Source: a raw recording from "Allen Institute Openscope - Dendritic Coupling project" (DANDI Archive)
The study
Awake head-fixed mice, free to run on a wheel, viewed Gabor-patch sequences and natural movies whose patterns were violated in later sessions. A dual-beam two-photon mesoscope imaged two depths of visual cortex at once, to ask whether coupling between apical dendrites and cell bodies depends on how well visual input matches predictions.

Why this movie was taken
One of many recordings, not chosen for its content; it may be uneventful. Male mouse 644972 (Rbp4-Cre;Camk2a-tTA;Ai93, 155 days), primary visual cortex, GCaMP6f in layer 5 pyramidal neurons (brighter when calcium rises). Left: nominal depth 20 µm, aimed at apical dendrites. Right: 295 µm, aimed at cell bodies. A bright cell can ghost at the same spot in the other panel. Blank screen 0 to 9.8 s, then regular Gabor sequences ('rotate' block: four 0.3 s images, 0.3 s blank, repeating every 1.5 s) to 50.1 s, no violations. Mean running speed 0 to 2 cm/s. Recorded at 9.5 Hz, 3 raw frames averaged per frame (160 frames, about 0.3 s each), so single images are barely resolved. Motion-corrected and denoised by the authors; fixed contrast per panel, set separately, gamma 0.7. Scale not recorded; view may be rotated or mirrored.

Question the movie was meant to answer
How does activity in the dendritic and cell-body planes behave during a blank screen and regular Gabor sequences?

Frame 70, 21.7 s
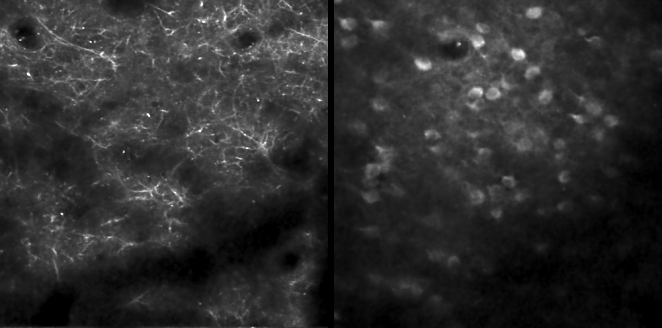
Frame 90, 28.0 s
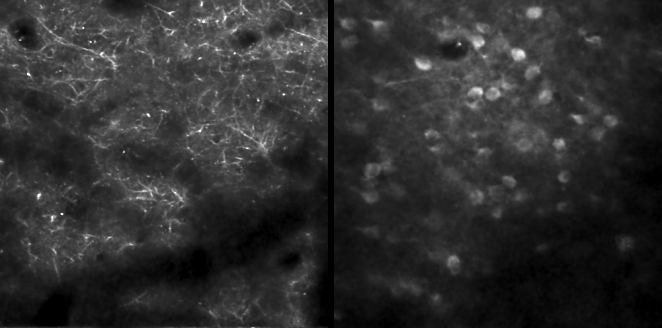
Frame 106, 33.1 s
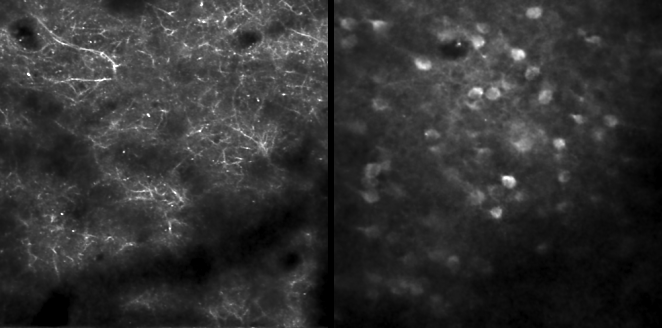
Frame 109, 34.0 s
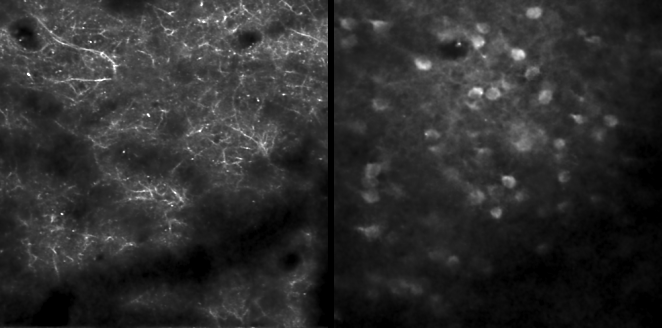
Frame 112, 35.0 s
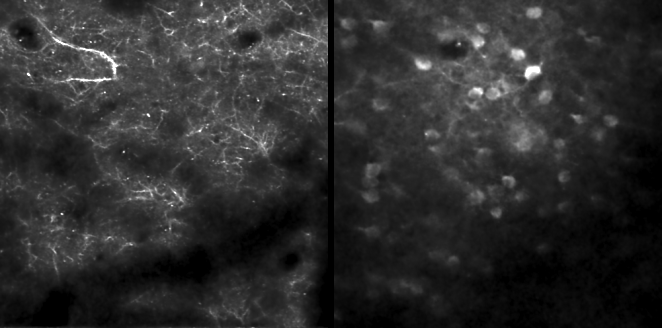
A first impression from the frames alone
A thin deep process ramps slowly for seconds, flares, then leaves a long tail. Seen: the line is absent or barely visible at 24.3 s, faint at 25.5 and 27.1 s, clearer at 28.0 s, and bright along its length at 28.4 s. It is still traceable at 29.9 and 31.2 s and nearly gone by 32.8 s. The notes call it a real deep process but do not treat its time course. Other dendrites here fill within one or two frames and clear in about a second. Inference: a gradual build-up over roughly 3 s before the flare suggests sustained low-rate firing before a burst, a subthreshold or plateau-like dendritic calcium rise, or a neurite type that differs from the tuft branches (an axon or oblique dendrite). Local movement into focus is the main alternative.

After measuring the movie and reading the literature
Denoising probably smears a brief dendrite flash
The faint glow seen for about three seconds before and after a thin nerve process flashed is almost certainly an echo of the flash left by noise-removal software, because brief flashes in the dendrite view of all six movies show the same low, flat shoulders lasting the same number of camera frames.

A thin process in the cell-body plane was reported to brighten slowly for 3 s, flare, then fade over seconds. The deciding test, the same line in non-denoised data, could not be run because only denoised movies are available.

The flare is real: about 3 movie frames (90-92), along the whole line, with nothing at the same place in the dendritic panel. The early phase is not a ramp. Signal stays at baseline through frame 79, steps up over frames 80-82 and is then nearly flat at about a tenth of the flare. A similar level follows the flare and falls at frames 101-103. The plateau has the flare's spatial pattern, and the picture neither shifted nor sharpened at the onset. Echoing the flare over 10 movie frames, or 30 raw frames, to each side explains 95% of the variance outside it and fits the early part better than any ramp.

Unrelated events do the same. Of 220 automatically found brief-event ROIs in six movies, 193 have a positive shoulder before the event; merging those that peak together leaves 109 of 123. In 6 of 6 dendritic planes the edges lie near 10 movie frames on both sides. The shoulder lasts about 3.3 s at 9.5 Hz, 2.9 s at 10.7 Hz and 2.8 s at 11.2 Hz, though each faster rate is one movie. Biology does not count camera frames, and indicator kinetics cannot precede an event. Simulated transients show the shoulder only when a leak is added.

Against this: 14 of 123 events lack the shoulder, and the cell-body planes, including the plane type of the target, are noisy and give the expected width in only 3 of 6. The target's shoulder is larger than most, a 5% residue follows frame 103, some background lines also rose after the flare, and the picture changed at frames 101-104. A small real slow component therefore cannot be excluded.

The cause is inferred. The record says the movies were denoised but not how. A denoiser using about 30 frames on each side, such as DeepInterpolation, would do this, but that paper could not be opened. Averaging by three frames cannot spread light over ten. The nearest opened work warns that such methods distort kinetics when imaging is slow (PMC10766531; PMC10555843); the passages read do not show this pedestal. What is added is its size and width in these six files. There, weak dendritic signal within about 30 raw frames of a strong brief event should not be read as a precursor or tail.

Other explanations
(1) Sustained firing, or a subthreshold or plateau calcium rise: predicts a ramp or irregular transients, with a duration unrelated to frame count. Against: flat, uniform, symmetric, and frame-locked in 6 of 6 dendritic planes. 0.02 as main cause; a small real component under the echo is not excluded without raw data. (2) A slower neurite type: the flare core lasts about 3 movie frames like other events, and other dendrites have the same shoulders. Below 0.01. (3) Focus or lateral shift: no shift or sharpening at the onset. Below 0.01 for the onset; picture changes at frames 101-104 could contribute to the tail's end. (4) Ghost: left panel flat at the flare. The small bump at 112-113 coincides with a strong left-panel event there and is probably crosstalk. (5) Selection bias: rejected by simulation. (6) The preparation of this excerpt: 3-frame averaging can spread a signal by at most one movie frame, and shrinking and fixed contrast act within a frame, so none makes a +/-10 frame echo (inference). Video compression is not excluded by a direct test, but an echo symmetric about arbitrary events with fine line shape is not expected from it (inference). About 0.01.

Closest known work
Nearest opened: PMC10766531 (SRDTrans; passages): denoisers that rely on adjacent frames (DeepCAD, DeepInterpolation) distort fluorescence kinetics when imaging is slow. Same: calcium imaging, slow rate, same class of cause. Differs: the passages read show no frame-locked pre-event pedestal. PMC10555843 (SUPPORT; passages): DeepInterpolation predicts the current frame from past and future frames and is biased when imaging is not fast relative to the signal. Same mechanism; mainly voltage imaging; no pedestal in the passages read. Others, passages only: PMC12552699 over-smoothing; PMC11519979 comparison of small and large windows; PMC9931589 and PMC9440141 DeepInterpolation as comparator; PMC6974354 V1 layer 5 soma-tuft coupling, no seconds-long ramp in the passages found. PMC8833814 (DeepInterpolation) could not be opened. Left as new: only the measured size and width of the echo in these files.

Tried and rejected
Ramp fit to the pre-flare part (worse than the echo). Segment timing and kymograph for travel (none). Parallel background lines (no step as sharp, but up to +6 post and one at -12). Registration and sharpness (no change at onset; changes at 101-104). Crosstalk. Selection-bias simulation. Pseudo-event null and merging of simultaneous ROIs. Cell-body planes gave few, noisy events with real decay mixed in (pre-shoulder 0.7-0.8% at 11.2 Hz), so they were not used for edge timing. Several cells brightened with the line; one coincidence does not identify a parent soma.

